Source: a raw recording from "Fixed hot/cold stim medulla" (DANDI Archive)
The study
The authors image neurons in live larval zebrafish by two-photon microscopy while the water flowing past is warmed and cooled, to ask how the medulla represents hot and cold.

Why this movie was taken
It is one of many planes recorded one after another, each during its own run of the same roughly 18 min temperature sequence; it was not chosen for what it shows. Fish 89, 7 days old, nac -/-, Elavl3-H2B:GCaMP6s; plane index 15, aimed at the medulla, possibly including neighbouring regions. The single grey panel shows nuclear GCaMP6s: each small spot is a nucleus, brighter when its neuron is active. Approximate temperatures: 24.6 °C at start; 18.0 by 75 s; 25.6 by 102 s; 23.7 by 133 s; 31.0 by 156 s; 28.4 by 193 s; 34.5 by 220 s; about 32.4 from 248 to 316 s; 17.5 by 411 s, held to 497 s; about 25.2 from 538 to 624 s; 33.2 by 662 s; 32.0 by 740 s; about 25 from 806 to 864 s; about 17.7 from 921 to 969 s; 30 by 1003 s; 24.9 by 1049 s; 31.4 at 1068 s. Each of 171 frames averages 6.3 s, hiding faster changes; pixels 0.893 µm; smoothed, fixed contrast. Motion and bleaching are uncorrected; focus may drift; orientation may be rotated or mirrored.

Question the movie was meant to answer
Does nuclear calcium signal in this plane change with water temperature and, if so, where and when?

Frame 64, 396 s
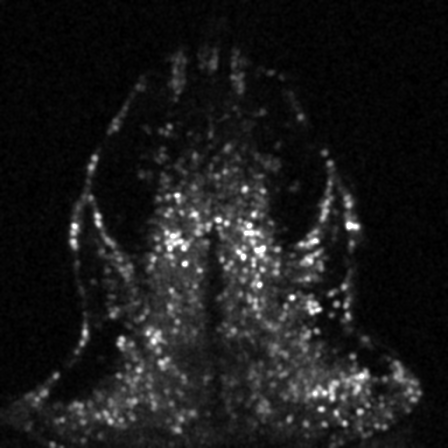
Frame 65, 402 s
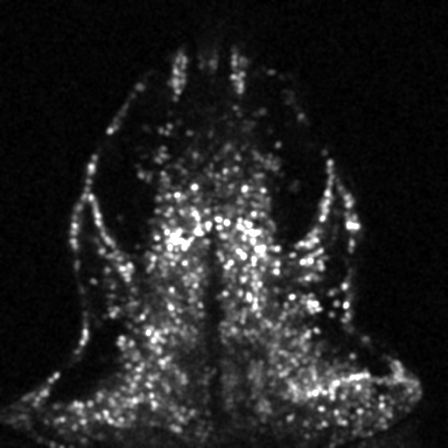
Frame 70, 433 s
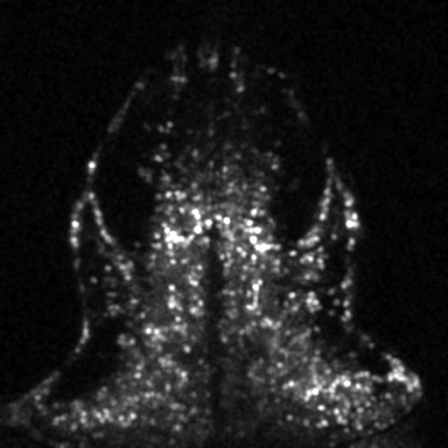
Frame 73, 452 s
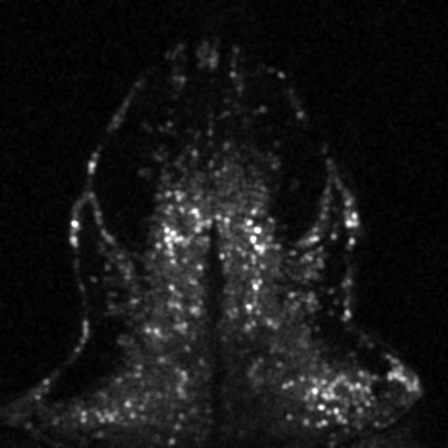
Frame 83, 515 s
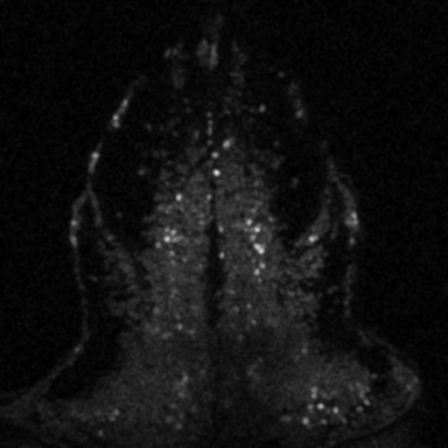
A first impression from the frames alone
Sustained cold core embedded in a transient cold-responsive population. Seen: in both cold holds most recruited neurons fade within seconds of the water settling (from 421 and 924 s). A smaller bilateral core stays bright to 503 and 974 s, then dims in place on rewarming. Established: nuclear GCaMP6s clears slowly, but not over 80 s. Inference: neighbouring neurons may carry cooling and cold level separately. Swimming, arousal and temperature-dependent fluorescence are not excluded, and outline cells share much of the time course.

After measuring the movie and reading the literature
Most cold-activated hindbrain neurons fade; few persist
When the water around a larval zebrafish was cooled to about 18 °C and held there, most hindbrain neurons that lit up faded within about 20 to 40 seconds, while about one in ten of them, scattered among the rest, stayed bright until rewarming; why they differ was not tested.

Not tested first: the tail was not recorded, and ramp rate was never varied independently of end temperature, so neither cause nor mechanism is established here.

What is seen is firm. When the water settled near 18 °C in the first hold, 258 of 403 responding nuclei lost over 85% of their signal by its end, with a time constant near 18 s, while 47 kept more than half. On rewarming, the persistent cells fell within about 20 s. In the shorter second hold 34 of those 47 persisted again and 222 of the 258 stayed below half, so the property belongs largely, though not entirely, to the cell. All five other movies contain both kinds with partial repeatability (rho 0.43-0.65). But fading was the majority outcome in the second hold in only two of those five.

The persistent cells are not a separate core: the distribution has no gap. They are spread through the field, with marginal ear-level enrichment (10 of 49 against 30 of 304, p = 0.048), and a median 11 µm from the nearest transient cell.

The reading that one group signals cooling and the other cold level is half supported. In held-out data, level beats cooling rate in 47 of 47 persistent cells. Pure cooling rate loses to an adapting cold signal in 258 of 258 transient cells. Yet a rate signal active only in the cold does nearly as well: adaptation beats it in 169 of 258. In the main plane transient cells mostly ignore cooling from 32 to 25 °C (17 of 258 respond), but in fish 72 21 of 45 respond, so that gating is not general.

Could the handling of the data have made this? The 6.3 s averages hide single events and the display saturates some nuclei, but neither makes a 20-40 s fade, and removing saturated cells changes little. The single plane drifts in focus in step with the cold peak, which may mis-sort cells; neighbouring planes argue against it as the whole cause. Non-responsive nuclei also brighten by 36-67% at the cold peak, so some shared light is present, although ring subtraction leaves the split intact.

Behaviour remains the main rival: 169 of 258 transient cells had their largest rise in the same frame.

I found no source paper. Adapting cold responses that encode end temperature are known in mouse spinal projection neurons, and adapting beside non-adapting temperature cells in flies. What is left as new is seeing this graded range cell by cell in the zebrafish hindbrain.

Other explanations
1. Swim, struggle or arousal bout at the cold extreme drives the transient group (about 20%). For: 169 of 258 transient cells have their largest rise in the one frame 65, with another jump at frame 146, and the sharpness ratio dips slightly at 65 (0.92). Against: 59/185 in plane 16, 55/208 in plane 13, 18/96 in fish 95 and at most 7/45 in fish 72 share the modal frame; the motion event at 635 s raises the group by only 0.08, the same as the core (0.06). Not excluded; one motion event is a thin test.
2. Cold-gated cooling-rate coding (about 10%): nearly as good as adaptation; needs independent ramps.
3. Pure cooling rate (about 1%): rejected per cell.
4. Focus drift as sole cause (about 2%). Against my reading: match to the quiet template falls to 0.5 at the cold peak and recovers to 0.8 in the hold, in step with the fade. For it not being the cause: neighbouring planes show the same time courses and identity partly repeats. It can mis-sort single cells.
5. Temperature-dependent fluorescence, scatter or neuropil (about 1%). Against my reading: non-responsive nuclei also rise, from 0.078 to 0.106 early in hold 1 and 0.131 in hold 2 (36% and 67%), falling to 0.088 late. Same-temperature fading excludes a thermal effect as its cause, and ring subtraction keeps the result, but some shared light is present.
6. Indicator kinetics, saturation or bleaching (about 1%): rho survives removing saturated cells; responses return in hold 2; core falls within about 20 s of rewarming.

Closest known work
Nearest, opened: PMC8374708 (passages), mouse spinal lamina I projection neurons. Same: cold responses decline within seconds at stable cold, encode end temperature rather than amount of change, average threshold 23 °C; a small number respond more at colder baselines. Differs: mouse spinal cord, skin ramps with short holds. Left as new: the per-cell range of persistence in larval zebrafish hindbrain over an 80 s hold, partly repeated in a second hold.
PMC10624821 (opened, passages): Drosophila. Same: non-adapting absolute-temperature cells beside fast-adapting ON cells. Differs: insect; ON cells track rate regardless of absolute temperature.
PMC9831669 (opened, passages): mouse spinal cold circuit; no matching split in those passages.
PMC10572325 (not opened; abstract): Drosophila larval cold nociceptors burst during fast cooling.
PMC8996001 (not opened; abstract): hypothermia as larval zebrafish anaesthetic.

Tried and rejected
Rejected: pure cooling rate, for every transient cell in the main movie; temperature-dependent fluorescence, saturation and neuropil as sole causes; a discrete two-class split (no gap in the histogram; no log-scale gain from one to two mixture components, a check, although raw-scale mixtures do prefer two or three, as any skewed distribution would). Failed or unusable: z-matching to plane 13 (template correlation about 0.1); two guessed paper ids not in the collection. Withdrawn from my first draft: that fading is the majority in the second hold of every movie, and that cold gating is general.

